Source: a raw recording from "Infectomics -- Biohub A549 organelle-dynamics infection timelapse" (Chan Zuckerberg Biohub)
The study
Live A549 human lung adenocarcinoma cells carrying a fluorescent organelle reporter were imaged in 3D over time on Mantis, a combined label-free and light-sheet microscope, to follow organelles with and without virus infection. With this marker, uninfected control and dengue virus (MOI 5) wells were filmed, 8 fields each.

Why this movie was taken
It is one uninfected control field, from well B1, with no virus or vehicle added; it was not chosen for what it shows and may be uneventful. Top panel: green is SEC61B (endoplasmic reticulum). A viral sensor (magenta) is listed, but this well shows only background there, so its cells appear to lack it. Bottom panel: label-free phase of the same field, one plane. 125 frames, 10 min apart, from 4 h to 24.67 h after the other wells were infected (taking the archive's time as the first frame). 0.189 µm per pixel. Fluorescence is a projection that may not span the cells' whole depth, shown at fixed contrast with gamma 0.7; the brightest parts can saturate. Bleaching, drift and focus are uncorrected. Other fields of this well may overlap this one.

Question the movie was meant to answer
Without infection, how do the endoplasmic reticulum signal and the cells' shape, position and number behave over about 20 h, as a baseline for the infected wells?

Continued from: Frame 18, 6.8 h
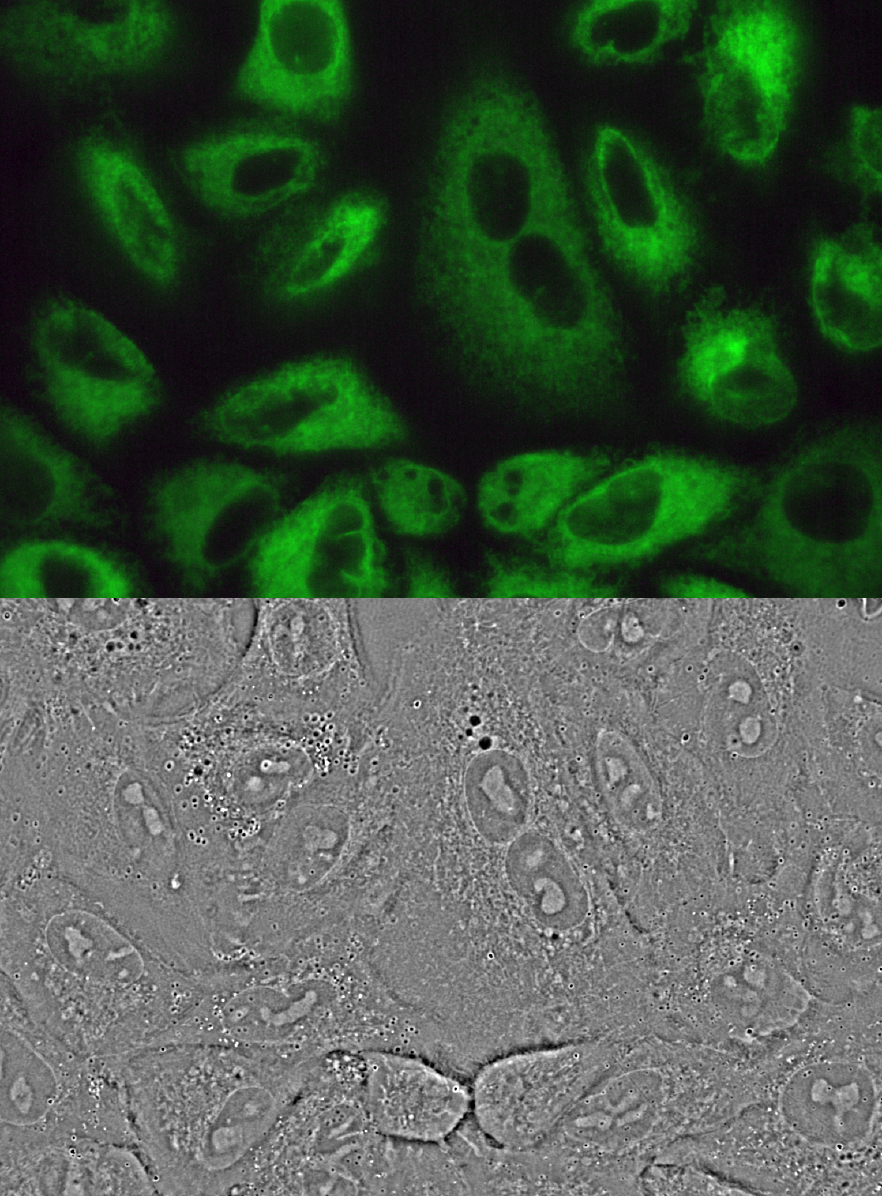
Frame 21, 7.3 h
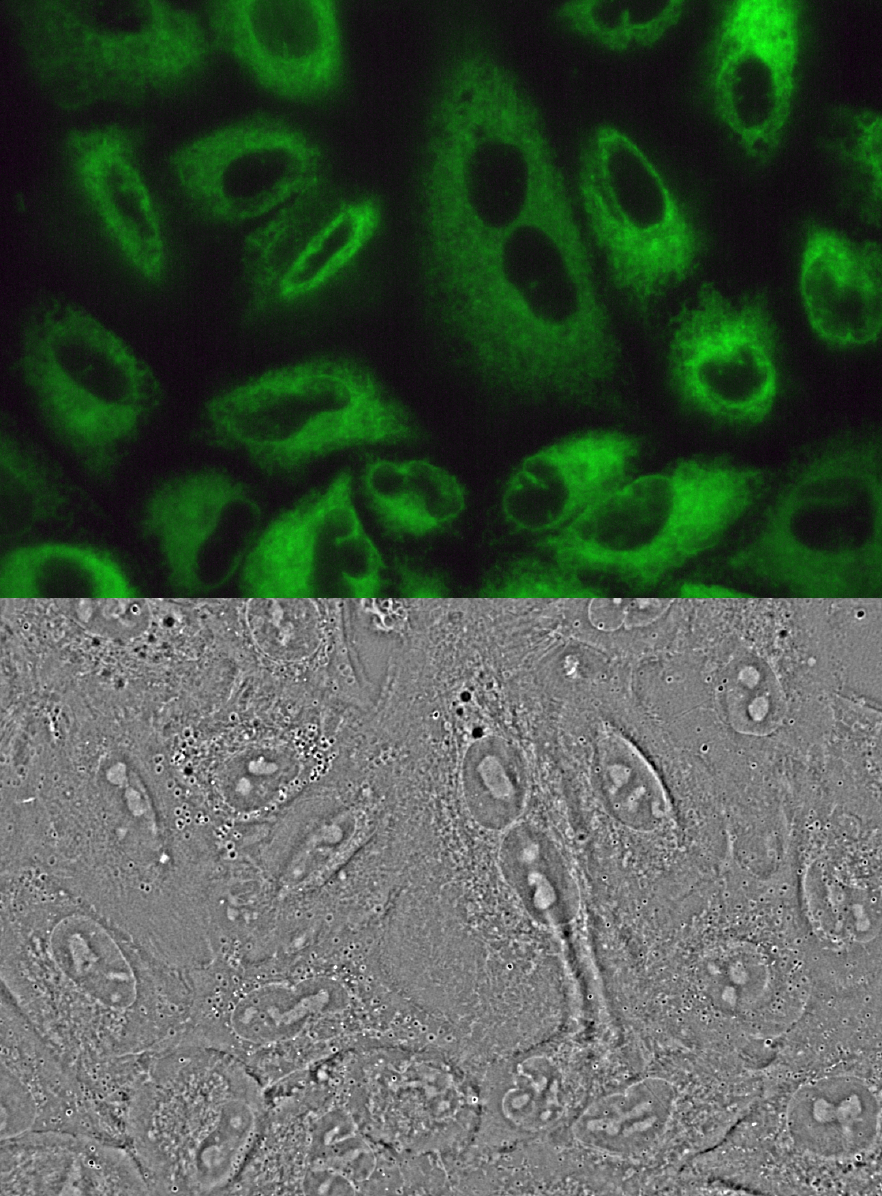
The two daughters rebuild interphase nuclei within about half an hour, and the process leaves them lobed. In each, the small ER-free compartments enlarge and run together behind SEC61B-positive rims from 7.0 h. By 7.3 h one daughter has a single round nucleus crossed by short ER spurs, while its sister has a two-lobed or curved one. The compartments were therefore mostly nuclear lobes, and the spurs are probably envelope trapped between chromosome groups as nuclear import swells the nucleus. This makes ordinary mitosis a plausible source of the folded nuclei seen here.

Both daughters flatten and lose their steep edges, and nucleolus-like bodies return in the rounder nucleus. The neck is still visible at 7.0 h; later the daughters sit further apart, but abscission cannot be timed.

The brighter left-pair cell's nucleus narrows markedly in both channels, probably squeezed or tilted. Long phase folds cross the central region at 7.2 and 7.3 h, perhaps ruffles or drifting material, without disturbing the ER beneath. No cell is lost.

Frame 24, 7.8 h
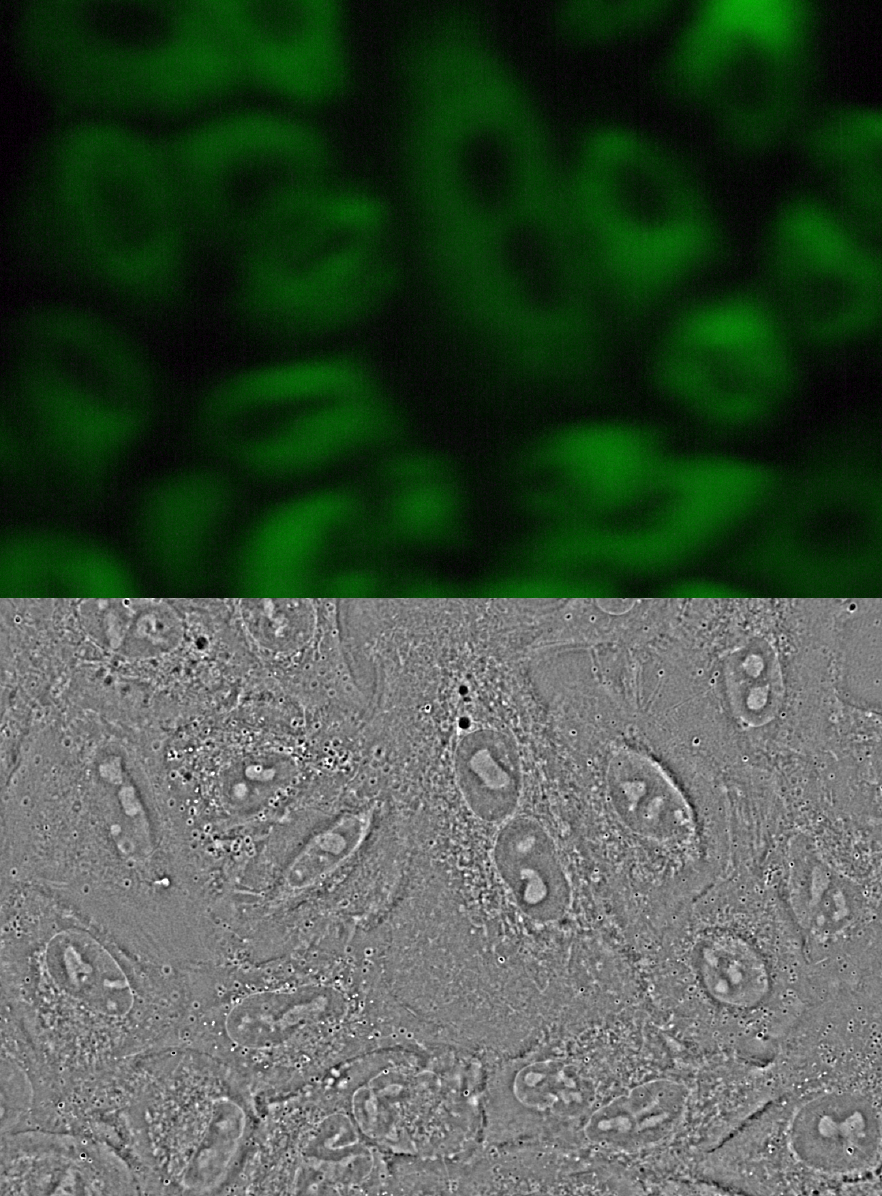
The two daughters settle further into interphase while keeping the irregular nuclei they formed after division. Through 7.7 h, one nucleus curves around a dense mass of ER and its sister keeps SEC61B-positive inward spurs, so envelope infolding outlasts the first hour after mitosis. Nucleolus-like bodies stand out in the sister by 7.8 h, consistent with resumed ribosome production.

Between that sister and the central cell, a compact folded body carries a faint SEC61B patch at 7.5 and 7.7 h. The patch also glows in the viral-sensor channel, where much brighter ER gives nothing, so it is probably autofluorescent material rather than ER. It shifts about 13 µm between these two frames and is gone by 7.8 h, which fits drifting cell debris better than either cell's margin.

The long phase folds jump across several cells by 7.5 h and vanish by 7.7 h, so drifting material fits better than the ruffles I allowed. At 7.8 h, SEC61B signal blurs everywhere while phase stays sharp: fluorescence defocus, not ER collapse. No other division or any loss is visible.

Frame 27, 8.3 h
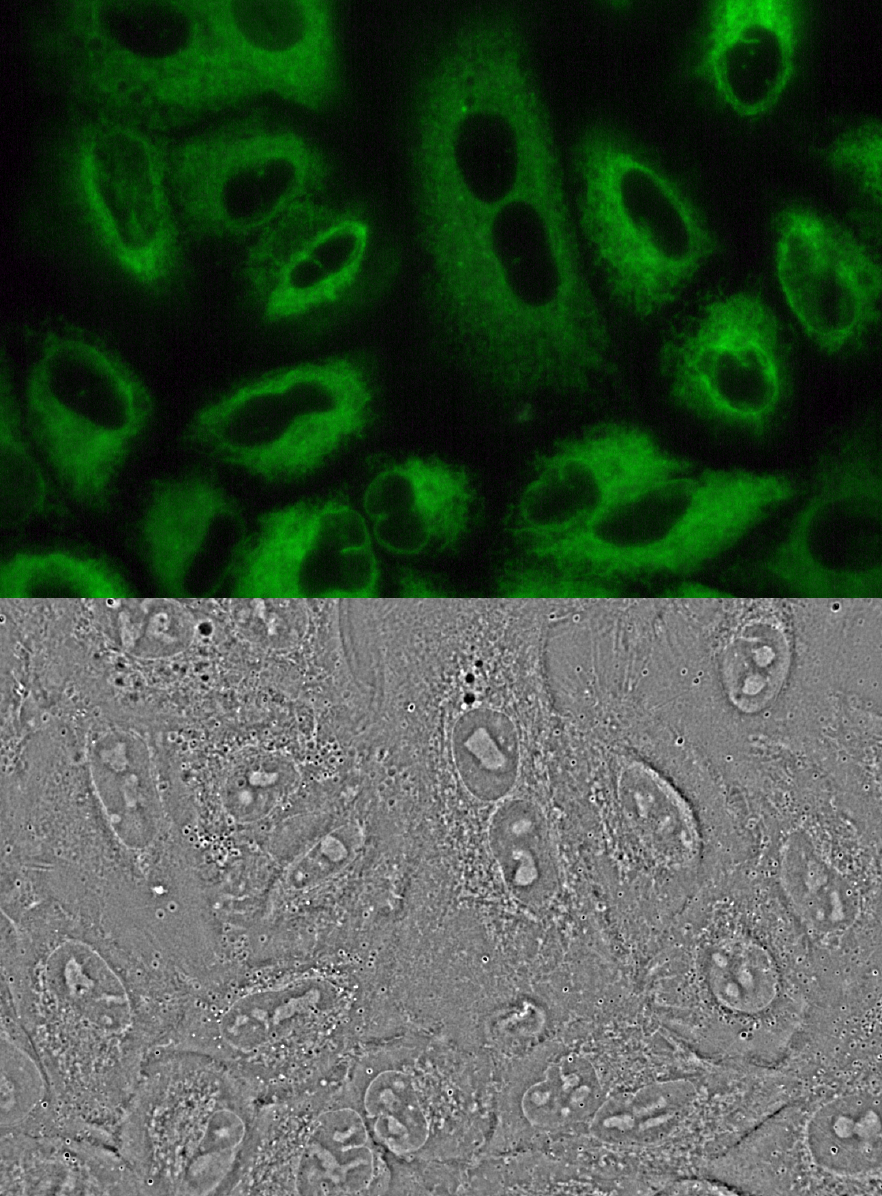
Sharp fluorescence returns at 8.0 h with the ER network and nuclear envelopes intact, which confirms that the 7.8 h blur was optical. Two compact, folded structures then appear in phase at 8.2 h. One, at the open edge beside the central cell's upper flank, is gone by 8.3 h and is probably a short-lived, actin-driven ruffle. The other lies between that cell's lower margin and the daughters. Its faint signal appears in both the SEC61B and viral-sensor channels, as at 7.5 h, so autofluorescent debris remains likelier than lifted ER.

The daughters keep indented nuclei nearly two hours after division, but the two change differently. The nucleus that had curved around ER looks rounder at 8.0 h and is then two-lobed, with a cleft on the side away from the massed ER. Its spur-bearing sister becomes a smoother oval, its spur clear at 8.0 h and shallower by 8.3 h; both show clear nucleoli. Beside the granule-rich cell, a narrow interphase nucleus shows a spur, then a nearly complete membrane bar, probably a deep fold viewed at changing depth. The central cell's two smooth, separate envelopes support binucleation, and its dark vacuoles again number more than two. No cell divides or dies.

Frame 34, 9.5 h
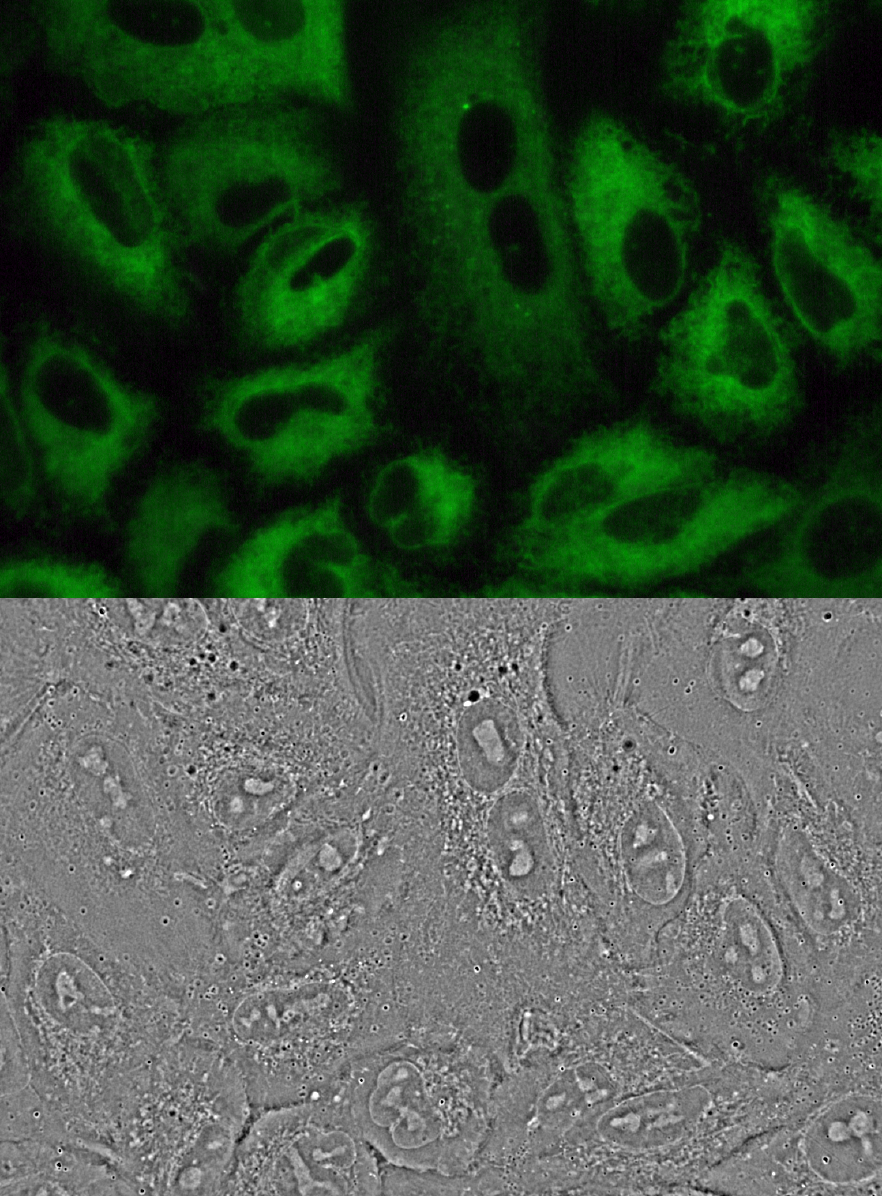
The central cell's right-hand neighbour repolarises, drawing its nucleus about 7 µm back from the open edge while most of its ER masses ahead of it. The shift builds from 8.5 h and holds, so it exceeds focus flicker; as the nucleus turns upright and shortens, granules and a dark vacuole lie within the ER-rich region. Compact ruffles flare at that open edge at 8.7, 9.2 and 9.3 h, so the nucleus moves away from the most active margin. Forces from actin and microtubule motors probably drive this. The next cell to the right changes differently: its compact ER spreads into a broad, angular territory and its round nucleus elongates after 8.7 h, consistent with flattening onto the substrate.

The clefted daughter's nuclear fold deepens by 9.0 h and now nearly separates two lobes, while its sister, whose nucleus first carried spurs, has a smoother oval nucleus. Post-mitotic folding is therefore still being reshaped almost three hours after division. The debris-like body between the central cell and the daughters changes shape but stays near the same place, so it may be loosely attached. No cell divides or dies.

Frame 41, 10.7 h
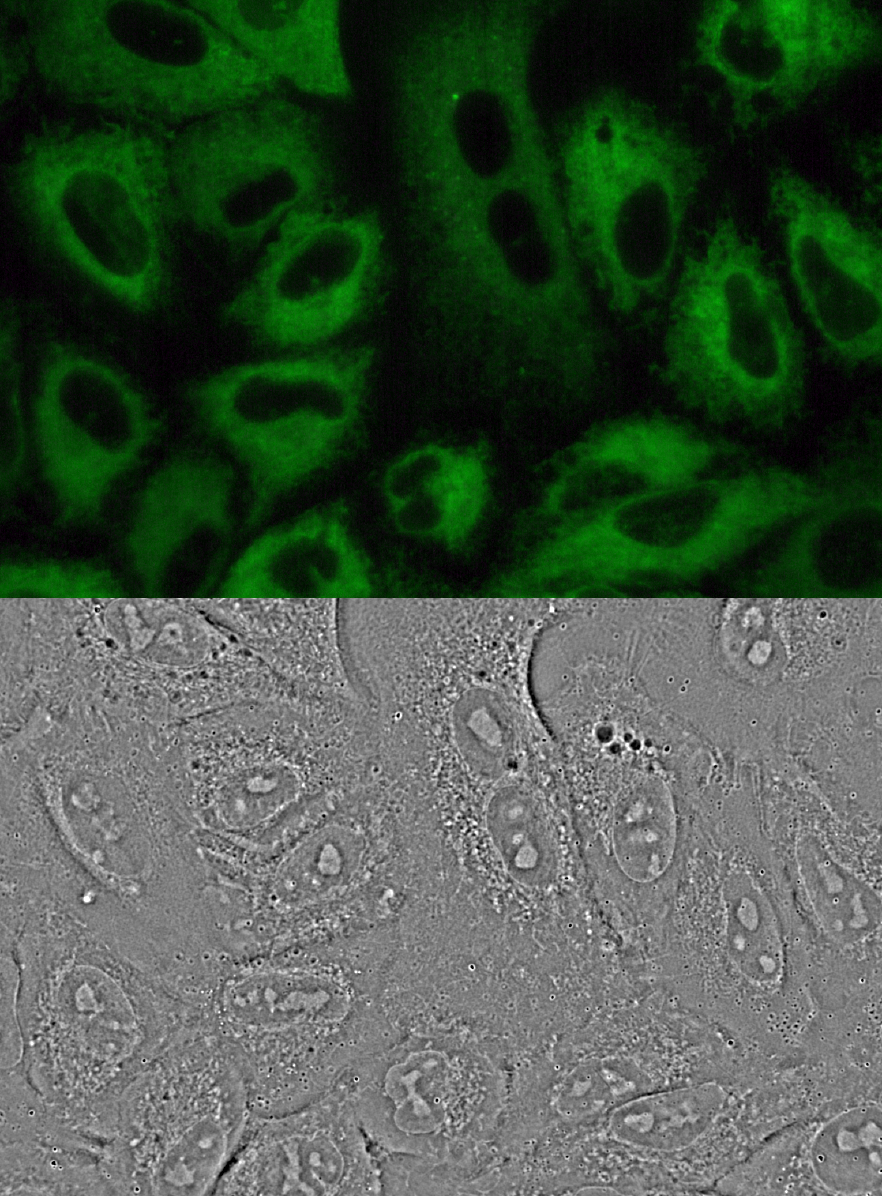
The central cell's right-hand neighbour, which had moved its nucleus rearward, now builds vacuoles on its open-edge side. A compact ruffle appears at its front at 9.8 h and another at 10.3 h, when dark vacuoles already lie just behind it. By 10.5 h they form a tight cluster, and the largest matches a hole in SEC61B signal that persists at 10.7 h. This order, after repeated ruffling at the same edge, supports macropinocytosis, with the new compartment displacing ER, although no ruffle is seen closing around fluid.

The brighter left-pair cell's nucleus widens again from about 10.0 h, so its earlier narrowing was reversible, probably through squeezing or tilting. The clefted daughter keeps its deep nuclear fold, visible in both channels, four hours after division.

The folded body between the daughters and the central cell is still there at 9.8 h but gone from that place at 10.0 h. A similar one appears over different cells at 10.0, 10.2 and 10.3 h, then is gone, which fits debris that came loose and drifted off. No cell divides or dies.

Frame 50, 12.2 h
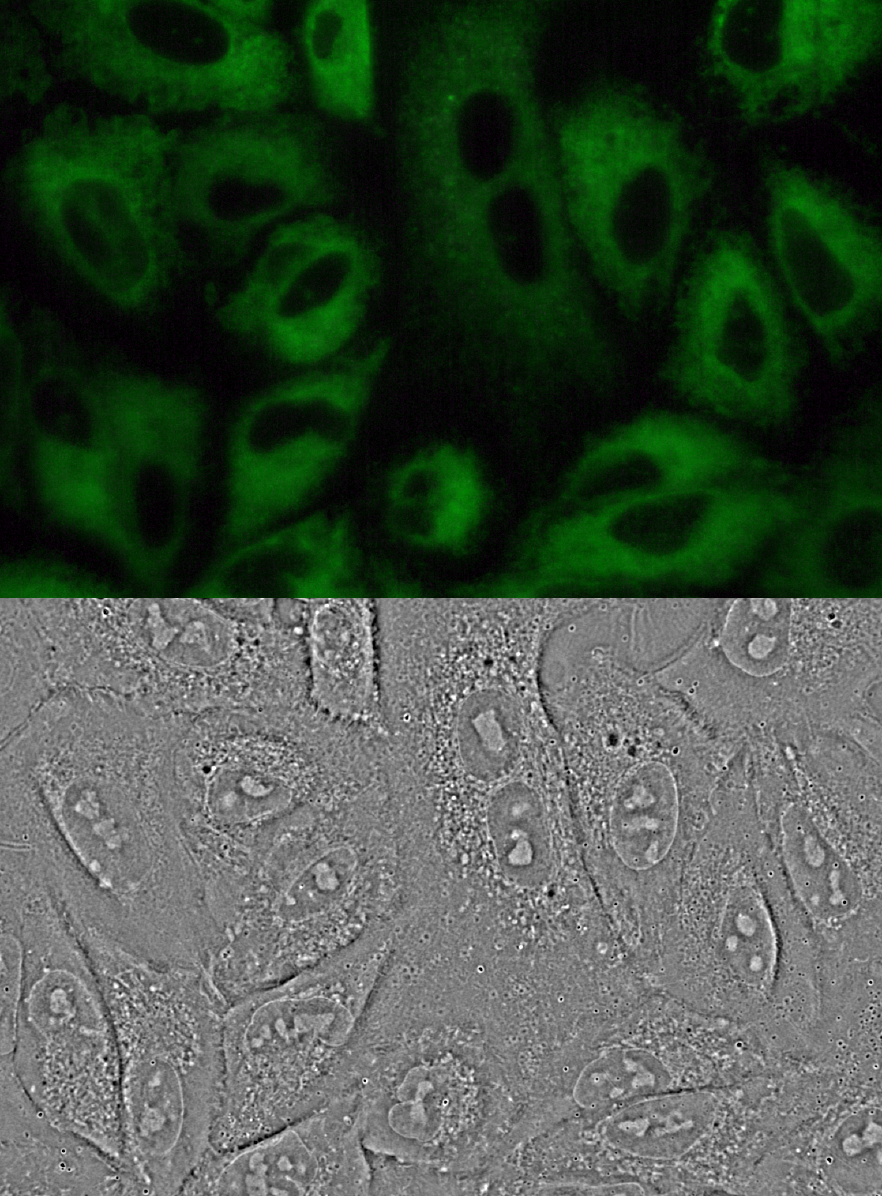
The triangular cell beside the central cell divides. It rounds up by 10.8 h and is a smooth ball held by fine retraction fibres at 11.0 h; its ER, until then a flat corner, contracts with it. By 11.2 h the body is rough, and at 11.3 h two cells stand in its place: a small spindle-shaped one and, beside it at the field edge, a rounded sister whose SEC61B rings an ER-poor centre. By 12.2 h the first is a narrow cell with a SEC61B-rimmed nucleus, small knobs along its margin, and nothing to suggest death. Chromosome segregation itself is not resolved.

At lower left, a cell with faint reporter crawls inward, its nucleus and ER moving together between two neighbours as their shared borders steepen in phase. The right-hand neighbour's vacuoles shrink and their ER gap closes, perhaps by fluid export, although defocus blurs SEC61B at 12.2 h. In the brighter left-pair cell, an ER-poor crescent appears beside the narrowed nucleus from 11.7 h, possibly a tilted nuclear lobe or an ER fold. The clefted daughter keeps its nuclear fold; no cell is clearly lost.

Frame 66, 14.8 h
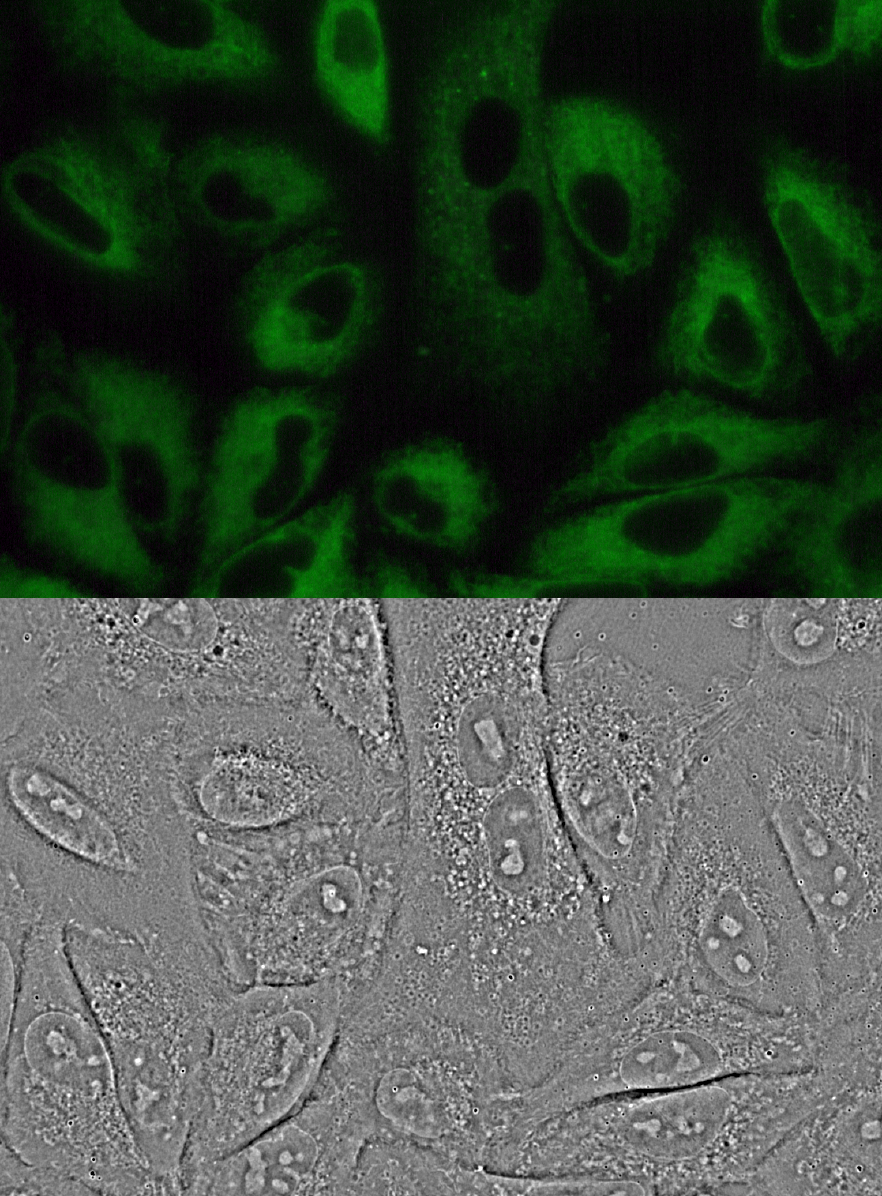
The cells reshape and turn their nuclei without dividing. The granule-rich cell below the left pair withdraws its ER-filled tail on the central cell's side, and its nucleus swings from nearly crosswise to upright, fastest between about 13.0 and 14.0 h, ending waisted at 14.8 h. Actomyosin and microtubule-motor forces on the nucleus probably turn it as the margin retracts.

The clefted daughter's fold shallows from 13.0 h, leaving one oval nucleus with a notch in SEC61B signal, so its envelope folding is reversible, over hours. In the brighter left-pair cell, the ER-poor crescent closes by 13.0 h and dense ER then indents the nucleus. Its paler left-hand neighbour's nucleus becomes slender, perhaps squeezed or tilted. The cell just above the pair, which was rich in granules at the start, thickens by 14.8 h into a steep-edged, granular oval.

The central cell's right-hand neighbour presses its nucleus against their shared border, where a narrow bare gap opens. Straight strands near its opposite margin from about 13.5 h are probably retraction fibres, and its vacuoles become hard to find. No cell is clearly lost.

